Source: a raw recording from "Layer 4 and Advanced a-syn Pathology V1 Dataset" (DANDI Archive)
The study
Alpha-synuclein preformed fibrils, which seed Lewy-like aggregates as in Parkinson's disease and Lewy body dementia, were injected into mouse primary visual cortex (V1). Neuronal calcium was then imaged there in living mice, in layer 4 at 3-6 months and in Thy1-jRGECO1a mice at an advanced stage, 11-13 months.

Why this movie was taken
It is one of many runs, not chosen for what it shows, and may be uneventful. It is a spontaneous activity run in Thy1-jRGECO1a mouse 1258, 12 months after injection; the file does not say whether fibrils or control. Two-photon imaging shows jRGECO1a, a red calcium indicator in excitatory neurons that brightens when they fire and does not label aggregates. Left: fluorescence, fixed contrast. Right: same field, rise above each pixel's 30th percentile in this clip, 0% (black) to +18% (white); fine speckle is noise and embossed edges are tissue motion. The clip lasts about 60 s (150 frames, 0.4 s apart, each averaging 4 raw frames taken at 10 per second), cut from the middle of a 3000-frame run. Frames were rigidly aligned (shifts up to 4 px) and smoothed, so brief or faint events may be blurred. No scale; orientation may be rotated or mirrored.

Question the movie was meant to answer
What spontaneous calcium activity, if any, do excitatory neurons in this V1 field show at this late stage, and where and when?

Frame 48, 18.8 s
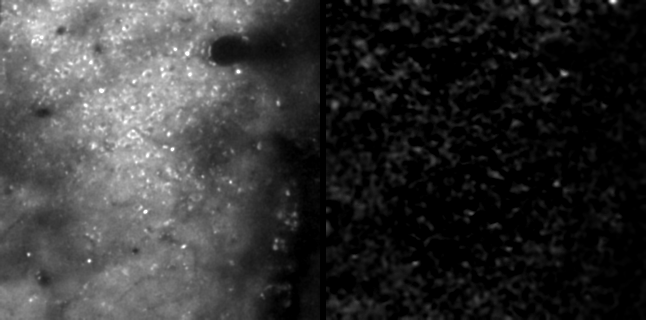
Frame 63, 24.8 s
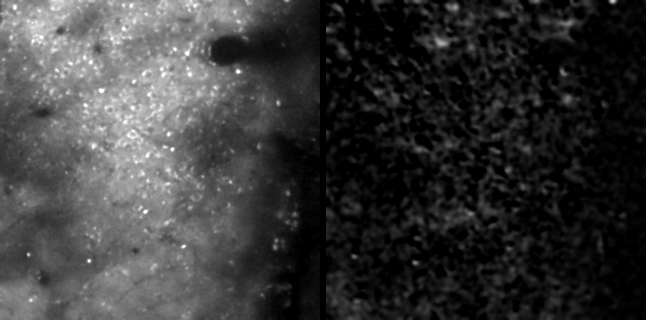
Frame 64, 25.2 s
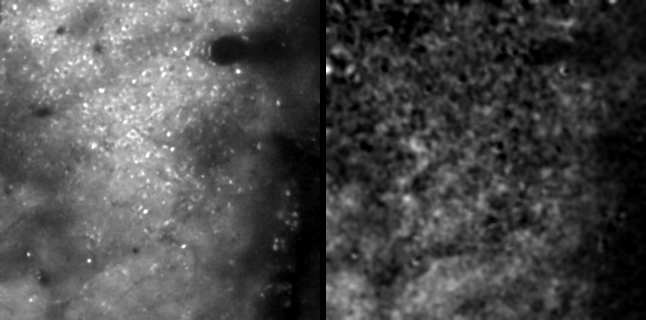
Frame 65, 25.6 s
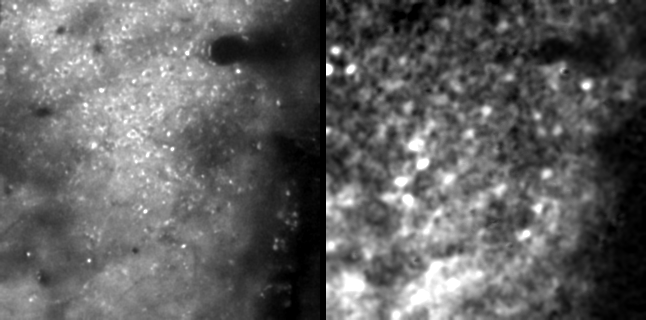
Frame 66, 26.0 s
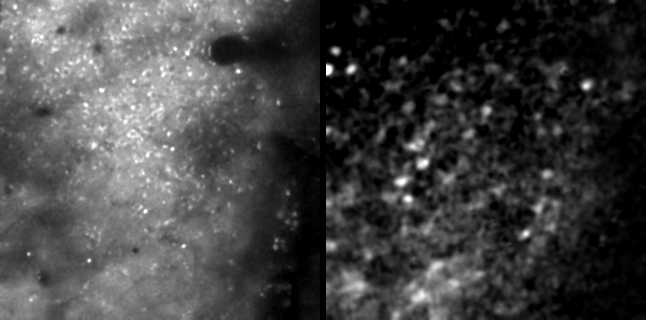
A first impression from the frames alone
Two populations: cells that fire repeatedly alone sit out the events, and event cells are mostly silent between them. Seen: the upper neuron active near 13.6, 16.8, 34.0 and 45.6 s shows no clear rise at the event peaks. The repeatedly active cell below the vessel (44.0, 54.8-56.0, 57.6 s) lies beside the event cell there and is not the same one. The four mid-field event bodies show little between events. Inference: this resembles the known spread from weakly to strongly population-coupled cortical neurons, but the split looks sharp. Faint signals at the upper cell, the upper mid-field cell and the cell below the vessel coincide at 57.6 s, so the solo cells could have coordination of their own.

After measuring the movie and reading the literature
Burst cells and solo cells rarely overlap
In this one-minute clip from mouse visual cortex, the neurons that flash together in three brief bursts are almost never the ones that flash alone, but so few cells were active that chance could explain most or all of this.

The test that would settle this, coupling over the whole 3000-frame run, could not be made; only 60 s is available. Within it the observation holds, but whether it reveals two populations cannot be told.

Three times, near frames 28, 65 and 127-128, scattered neurons and the neuropil brighten together for under two seconds. Cells chosen from two events join the third in 51 of 59 tests, against none in non-event windows. The named upper neuron flashes alone at frames 35, 43, 86 and 115 and is flat at all events. The active cell below the vessel is distinct from the event cell about 24 px away, although it rises just before event 2. Of 83 active spots, 25 joined two or more events and none of these fired alone; 44 of 45 with solo transients joined no event. These look like calcium signals, not refocusing: bright spots hugely outnumber dark ones and somata outlast neuropil.

The difficulty is the denominator. Hundreds of bodies are visible and most are silent. Of 374 found without regard to activity, 20 join an event and 12 flash alone, so unrelated sets would share 0.64 of a cell; none is shared (P = 0.51). Including every active spot, stricter thresholds still expect only 0.69-1.43 shared cells (P 0.21-0.49). The liberal threshold expects 2.6-5.2 and finds 0 or 1 (P 0.014-0.10), though 5 of its 43 solo spots may be false. Chance is therefore adequate for the clear cells, a real separation is possible, and power is low.

Active suppression is not shown: 8 of 60 matched pseudo-event triplets also had no solo cell joining (mean 2.1). Full-size joining would be seen (52/54 injections), half-size mostly missed (15/54). At 57.6 s, upper-mid and below-vessel cells do correlate (r 0.30), but the upper cell does not.

In the other movies, two from this mouse, cells in the most synchronous moments often fire elsewhere: 15/28, 10/16, 19/30 and 7/7, against 0/18 here. That contrast favours something distinctive here, yet those moments are different in kind and two are weak.

The nearest opened paper finds mouse V1 pyramidal cells spread continuously from soloists to choristers; macaque work agrees. Burst and suppression ensembles are known under isoflurane. No source paper was found, and injection and brain state are unrecorded, so nothing can be attributed to synuclein.

Seen: one small set of cells recruited repeatedly, with little solo firing. Untested: whether they are a separate class, why, and whether it lasts.

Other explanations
1. A real separation, either a sharp split or the extremes of graded soloist/chorister coupling. For: 0 of 25 repeat event cells fire alone; P 0.014-0.10 at the liberal threshold; 0/18 against 15/28 in the same mouse's 704. Against: P 0.21-0.86 at other settings. About 25% in total; a sharp, non-graded split about 15%.

2. Solo cells actively suppressed during events. For: 0 joins against a mean of 2.1 at matched pseudo-events; a post-event dip of roughly 4-11% in solo cells and neuropil. Against: 8 of 60 pseudo-event triplets also give 0 (p about 0.13); mean local response only -0.005; the dip is field-wide. About 5%.

3. Event bodies are an axial-motion artefact. For: structural correlation falls slightly at events (0.967-0.972 against median 0.984). Against: 1405 bright against 46 dark pixels beyond 0.05; no correlation of the event map with structure (-0.05 to 0.02); soma signal outlasts neuropil by about one or two frames. About 3%.

4. Weak joining by solo cells hidden by neuropil subtraction and smoothing: not excluded (half-size injections 15/54).

5. The sets occupy different parts of the field: partly true (median y 190 against 108). Stratifying by y-band lowers expected overlap only modestly.

PROCESSING: 4-frame averaging plus 1-2-1 smoothing cannot make one set of cells repeat three times, but hides weak or brief solo transients of event cells. Excerpting 60 s with three events is the main way an apparent split could arise.

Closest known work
Nearest: PMC6557841 (opened, passages): mouse V1 two-photon. Pyramidal cells show a broad, continuous distribution from soloists to choristers; one SST interneuron subtype is active but uncoupled. Same: area, method, spontaneous activity. Differs: continuous in pyramidal cells, no fibrils. Left as new only if real: a sharp, non-graded split among excitatory cells, which this clip does not establish.

PMC13171287 (opened, passages): macaque V1/V4; soloists and choristers are extremes of a continuum and some cells change with condition. It cites Okun et al. 2015, which I did not open.

PMC13333928 (opened, passages): isoflurane burst suppression in mice; distinct ensembles associate with bursts or suppressions. Differs in anaesthesia, cortex-wide imaging and ECoG. Brain state here is not recorded.

PMC8643497 (opened, passages): striatal fibrils, S1; higher correlations during whisking, not when stationary. No solo/event split in the passages read.

PMC6181368 (opened, passages): Thy1-jRGECO1a lines; fast decay, consistent with brief transients. No split in the passages read.

PMC8376248 (abstract opening only): V1 ensembles lasting weeks.

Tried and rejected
Not run: full-run coupling (frames not available); separation of cell types or fibril effect (no labels).
Axial motion as the source of event bodies: rejected on sign, structure and kinetics.
Same-day field matching: no registration peak above background, 4-5 SD.
Circular-shift test of solo joining: 1 against 9.5 expected, 0 against 3.6, 0 against 3.3 (percentile 5-13). Biased by selecting cells on non-event activity; replaced by pseudo-events with matched selection.
My first draft called the split fully explained by chance from mean-image bodies alone; repeating it with active spots included gave P 0.014-0.10 at the liberal threshold, so the verdict was weakened to "cannot tell".
The right edge (x > 245) was mostly excluded because motion streaks mimic solo activity.
Negative-going controls: 0-1 false solo cells on bodies; 5 of 43 at the liberal spot threshold, 0 at stricter ones.

